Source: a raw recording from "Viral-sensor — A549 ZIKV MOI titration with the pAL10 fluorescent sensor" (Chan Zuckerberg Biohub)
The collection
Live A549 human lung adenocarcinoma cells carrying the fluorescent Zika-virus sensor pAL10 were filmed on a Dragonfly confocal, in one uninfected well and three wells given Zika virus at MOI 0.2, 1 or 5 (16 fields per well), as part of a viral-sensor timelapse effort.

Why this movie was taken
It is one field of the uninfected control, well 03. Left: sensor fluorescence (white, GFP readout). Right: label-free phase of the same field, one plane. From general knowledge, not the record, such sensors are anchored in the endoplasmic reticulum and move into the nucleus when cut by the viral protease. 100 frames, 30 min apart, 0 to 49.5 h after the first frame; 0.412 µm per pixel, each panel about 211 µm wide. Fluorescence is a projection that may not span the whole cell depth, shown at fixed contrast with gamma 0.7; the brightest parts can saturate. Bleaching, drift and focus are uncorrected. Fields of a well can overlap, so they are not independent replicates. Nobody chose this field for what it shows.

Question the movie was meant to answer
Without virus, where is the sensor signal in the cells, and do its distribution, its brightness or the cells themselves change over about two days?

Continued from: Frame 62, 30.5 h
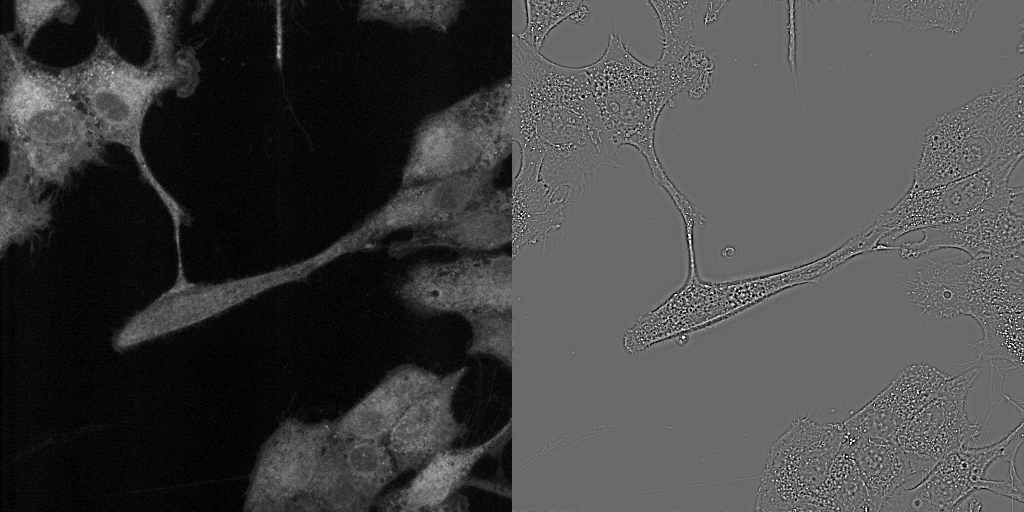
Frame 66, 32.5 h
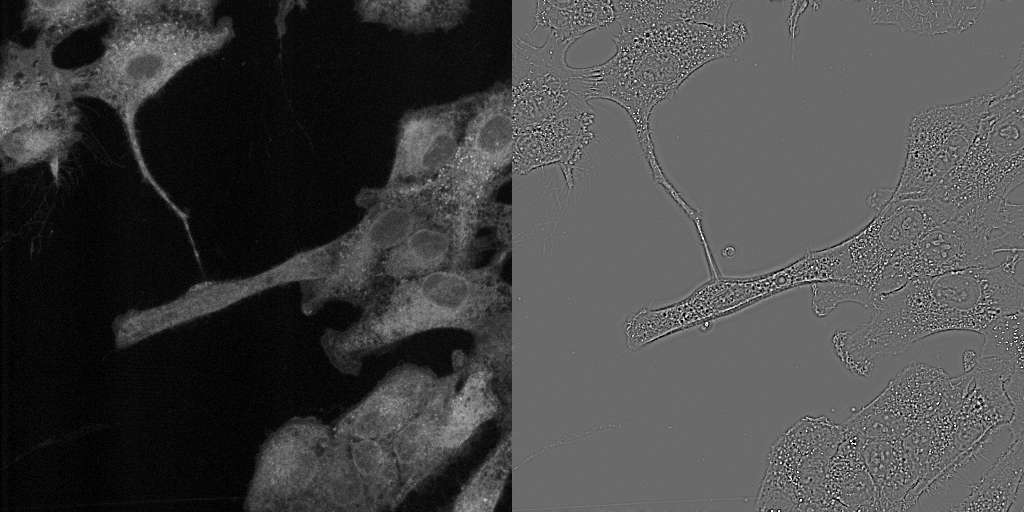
The right-hand group is moving as a loose sheet toward the cell that links the two groups, whose own advance has stalled: its blunt front holds its position, while its exposed tail shortens as neighbours spread along it. Just below, a right-group cell fans out a thin lamella by 31.0–31.5 h, meets the cell above at 32.0 h, then resolves into a narrower, downward-angled front. The lamella contains far less sensor than the granular cytoplasm behind it, as expected if actin pushes the edge forward before ER extends in. A bright lower-cluster cell also climbs beside its neighbours, nearly closing the gap to this group.

The granular cell turns its ruffle into a broad lamella, and its nucleus shifts to the upper right. Its link narrows to a sensor-poor thread at the far end but holds. At the left edge a cell retracts among branching fibres; two rounded bodies lie there at 31.5 h, and a blebbing cell is respreading by 32.0–32.5 h, a probable division.

Right-group nuclei come into view as dim ovals with bright rims, probably through flattening or focus, again showing no sensor release. One right-group cell already carries bright specks through its cytoplasm. The linking cell's nucleus stays indistinct.

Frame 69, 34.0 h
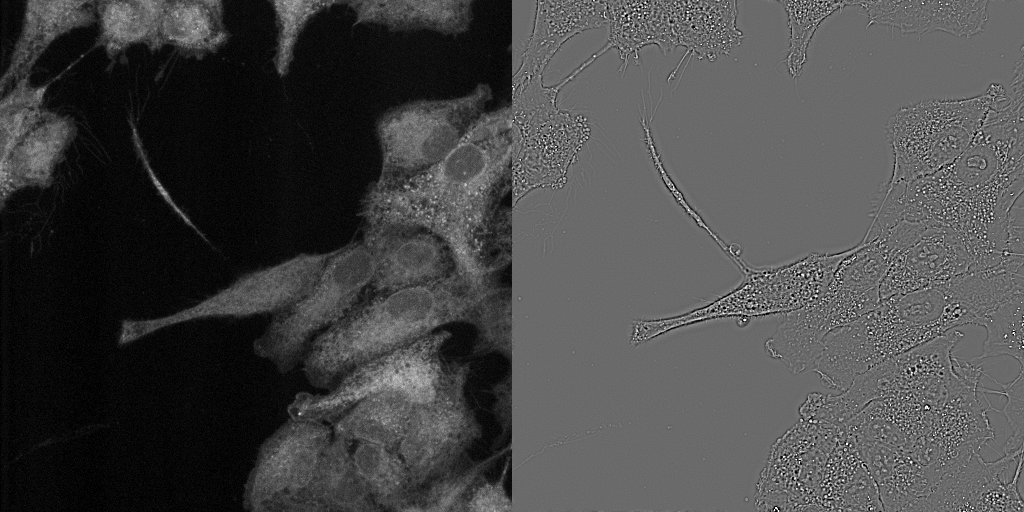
The granular cell loses its long link and probably divides. By 33.0 h it has pulled upward among retraction fibres, straightening the link. By 33.5 h the upper connection has let go and recoiled, and two rounded bodies at the image edge are respreading by 34.0 h. Mitosis explains this, though its timing is tight and a second cell could have entered. The sensor-rich remnant stays attached to the linking cell and re-extends about 30 µm along the old fibres, so it is probably still-motile cytoplasm left behind.

The linking cell's front narrows to a thin process while its body thickens nearer the right group, suggesting retreat or reversal. That group's fronts advance side by side below it. The bright lower-cluster cell spreads a sensor-poor lamella leftward by 33.5 h, which narrows into a sensor-filled process bridging the gap by 34.0 h, supporting ER following the actin-driven edge.

Right-group nuclei remain dim and rimmed, with no sensor release; the linking cell's stays indistinct.

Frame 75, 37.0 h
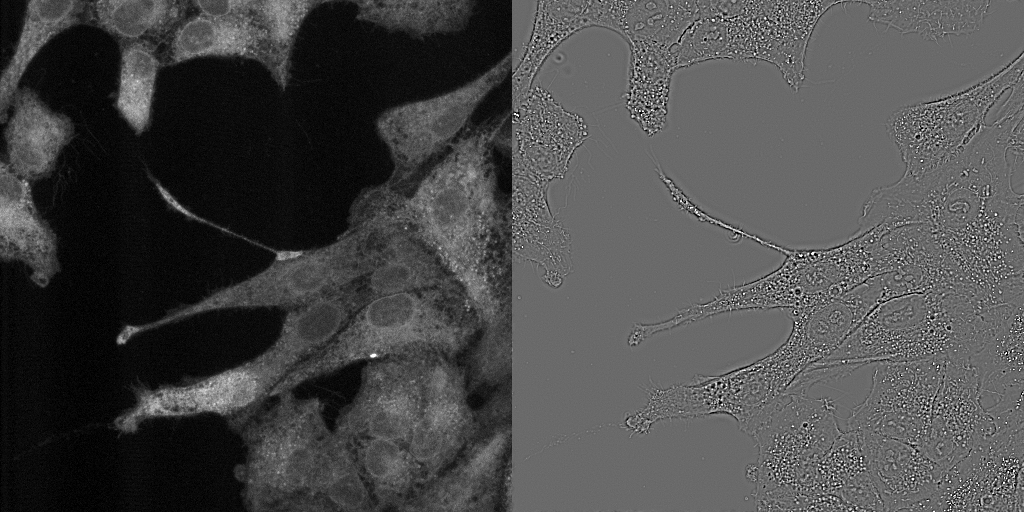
The bright lower-cluster cell breaks out of the cluster and becomes the fastest mover here, its front advancing about 70 µm. A ruffling, sensor-poor lamella broadens to a fan by 36.0 h, with sensor-rich cytoplasm behind it, then narrows into a filled process, repeating the actin-first, ER-later sequence. Its rear lets go around 35.5–36.0 h, opening a gap crossed by fibres. A right-group neighbour stretches after it, touching its rear.

The linking cell's body sinks into the right group while its front barely moves, supporting retreat. Its tail-like link fills with sensor down to a bright, anchored base by 35.0 h, probably as ER enters or it comes into the imaged depth.

The probable daughters at the upper edge separate and respread: one side joins its right neighbour, the other sends a blunt process toward the link without clearly meeting it.

The linking cell's nucleus finally appears as a faint, rimmed oval as the cell flattens, so its earlier indistinctness probably reflected thickness, not cleavage. Most other visible nuclei remain rimmed without accumulation.

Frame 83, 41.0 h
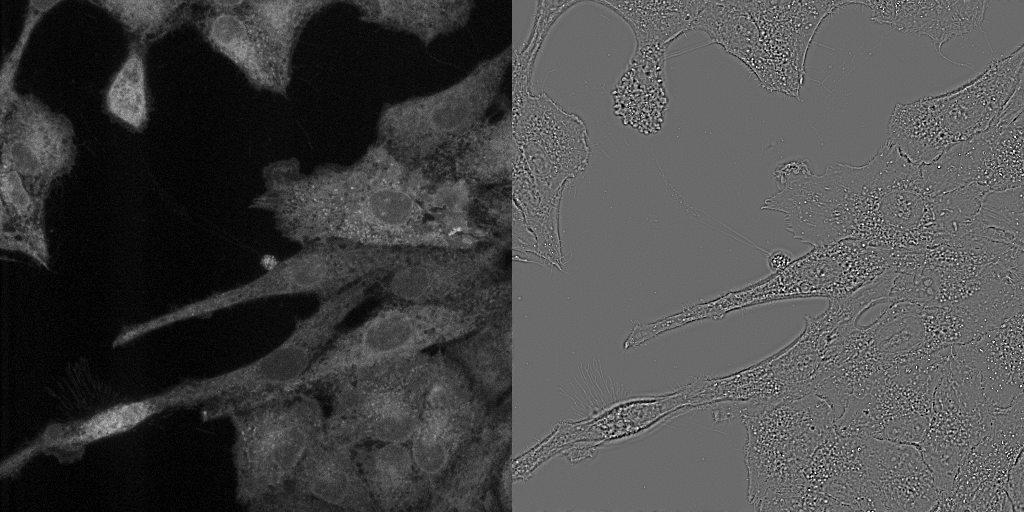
The bright cell is drawn out toward the left edge with a neighbour attached behind it, after several changes of front. Its ruffling lamella narrows by 38.5 h, the body compacts at 39.0 h, then re-extends toward a process entering from the left edge and meets it by 40.5 h. A competing upward lamella is lost by 41.0 h, leaving a comb of retraction fibres, as the cell draws into a spindle along that contact.

The sensor-rich remnant loses its far anchor after 39.5 h and by 40.0 h has recoiled into a knobbly ball on the linking cell. Its sharp contrast with that dimmer cell favours a separate cytoplasmic fragment over ER entering from it, as I suggested at 37.0 h.

The speckled right-group cell advances a lamella about 30 µm between 37.5 and 38.5 h, then slows as granular, sensor-bearing cytoplasm fills in. The blunt upper process swells while its neck thins, perhaps a body pulling free.

Spread cells keep dim nuclei. The bright cell's nuclear contrast is weak, without clear accumulation.

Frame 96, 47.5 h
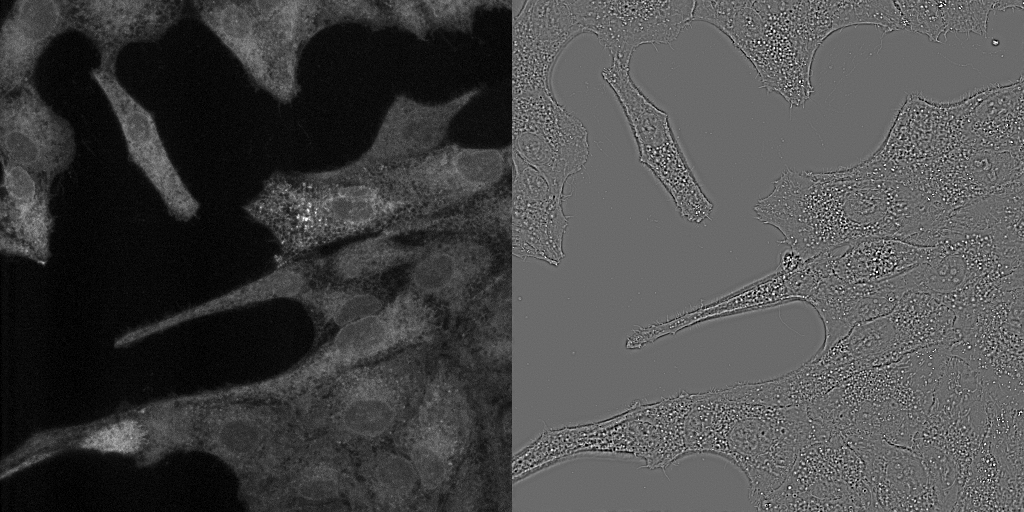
The linking cell divides, and one right-group cell gathers its sensor into bright granules without virus. The linking cell's body thickens at 45.5 h as its nucleus turns dark and irregular; at 46.0 h it is a smooth, lens-shaped body with its long process drawn back to a knotted strand. By 46.5 h two bodies lie apart across a gap crossed by fibres: one re-extends the process along its old path by 47.0 h, the other is an oval cell behind it. Mitosis explains this well, with one daughter inheriting the mother's anchored process.

The speckled cell's granules were modest through 43.0 h, although a bright patch beside its nucleus and a strong rim were present by 42.0 h. From 43.5 h the granules stand out, roughly doubling in contrast by 46.0–46.5 h; rim and patch dim by 47.5 h but the granules persist. Its general cytoplasmic signal does not rise, so gathering into condensed ER or degradative compartments fits better than new expression. Its nucleus stays dimmer than its rim, unlike cleavage.

The bright cell's trailing neighbour also divides: two dim, joined round bodies at 42.0 h respread by 43.0 h. The bright cell turns back toward the cluster by 44.0 h, then shifts outward again. The blunt upper cell pulls away as a spindle with a dim nucleus, still tethered by a narrow neck.

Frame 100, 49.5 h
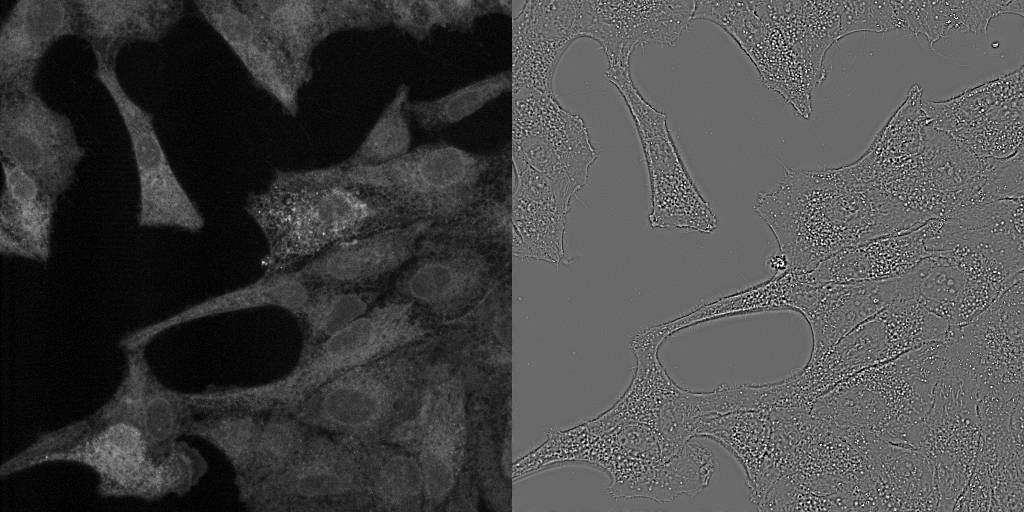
Two divisions carry the sensor through mitosis. In the lower cluster, a cell contracts at 48.0 h with a sensor-free bar across it, probably aligned chromosomes in the zone from which ER is excluded during mitosis (PMC9066052); two rounded, blebbing daughters follow at 48.5 h and are respreading by 49.5 h. The upper-right cell likewise rounds, with a small dark core, and by 48.5 h a neck joins two bodies that then respread, a probable division.

The bright cell's neighbour sends up a process that meets the linking cell's nearly stationary tip by 49.0 h and bridges the gap. The upper spindle fans out its front, still tethered behind.

The speckled cell's sensor forms a mesh around dark holes, perhaps ER displaced by vesicles or lipid droplets. Its brightness now alternates between frames along with much of the field, so focus probably contributes to its dimming since 47.0 h, but its granules stay in strong contrast.

Most nuclei still show rims without accumulation. The bright cell swings a broad lamella outward and flattens, and its nucleus comes into view with a rim, at about 0.8 of the nearby cytoplasmic signal at 49.0 h and 0.9 at 49.5 h. This is weak exclusion, perhaps from thickness, focus or a little free sensor, and not nuclear accumulation.

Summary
A549 cells hold the uncut sensor mainly in their cytoplasm, consistent with ER anchoring, while they crawl, divide and fill open space. At 0 h they are scattered. Through about 27 h they extend lamellae, pull against neighbours, release their rears along retraction fibres and often reverse; contact sometimes turns a cell away and sometimes leads to following or sliding past. Several cells that round and bleb (7.5–8.0 h, 15.5 h) re-adhere and travel on, so rounding alone does not mean death, and I saw no clear death. Probable divisions occur around 7.0–8.5, 19–20, 23.5–24.5, 25–26.5, 28–28.5, 31.5–32.5, 33–34, 41.5–43, 45.5–47 and 48–49.5 h, the last with two cells. Division and immigration probably both build the loose sheet: cells cover about 8% of the field at 0 h and about half by 49.5 h, still with gaps. Throughout, the sensor follows cell shape: it fills new processes after their thin, sensor-poor edges advance, and it is shared between daughters, while most discernible nuclei remain dim with brighter rims.

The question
Mostly answered for this field. Without virus, the sensor is mainly cytoplasmic and perinuclear, with dimmer, rimmed nuclei at 0, 14.0, 34.0 and 49.5 h, and no cell shows lasting nuclear accumulation. Exclusion is imperfect: nuclei blur in compact cells (6.0–6.5 h), and one bright cell's nucleus, about 0.7 of nearby cytoplasm at 35.0–37.5 h, reaches about 0.9 at 49.5 h. That is far from cleavage: in a Zika-infected field of the same experiment many nuclei were roughly 3 to more than 9 times brighter than their cytoplasm, some saturated, a state absent here. In a related dengue reporter, viral cleavage likewise sends an ER-anchored fluorescent protein to the nucleus (PMC9640912). The typical signal over cell-covered area falls by about 40%, most of it in the first 20 h; two other control fields fall by roughly a fifth to a third. Spreading, dilution by growth, bleaching and focus cannot be separated; a few cells stay bright or become speckled. The cells change greatly in position, shape and number. One control field cannot give a false-positive rate.

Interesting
1. One cell, already finely speckled from 32.5 h, gathers its sensor into bright granules from 43.5 h, with speck contrast roughly doubling by 46 h, and shows a mesh around dark holes by 49.5 h. This could be ER stress, vacuoles, lipid droplets or degradation of the sensor. The reorganization is fairly certain, its cause unknown. ER, lysosome and lipid-droplet dyes with z-stacks would separate these.

2. A sensor-rich remnant of a broken link re-extends at 34.0 h and recoils into a ball by 40.0 h. It may be a nucleus-free fragment that keeps ER and contractility; I am moderately confident, since a hidden membrane connection remains possible. A DNA dye, a membrane marker and bleaching across the junction would test this, and myosin inhibition would test the recoil.

3. Sensor-poor lamellae advance before sensor fills them (31–34 h, 34–37 h). Actin may set direction and ER follow along microtubules. The order is fairly clear, though thinness could hide ER at the edge. Imaging actin and ER together with a volume marker, with and without low-dose nocodazole, would test it.

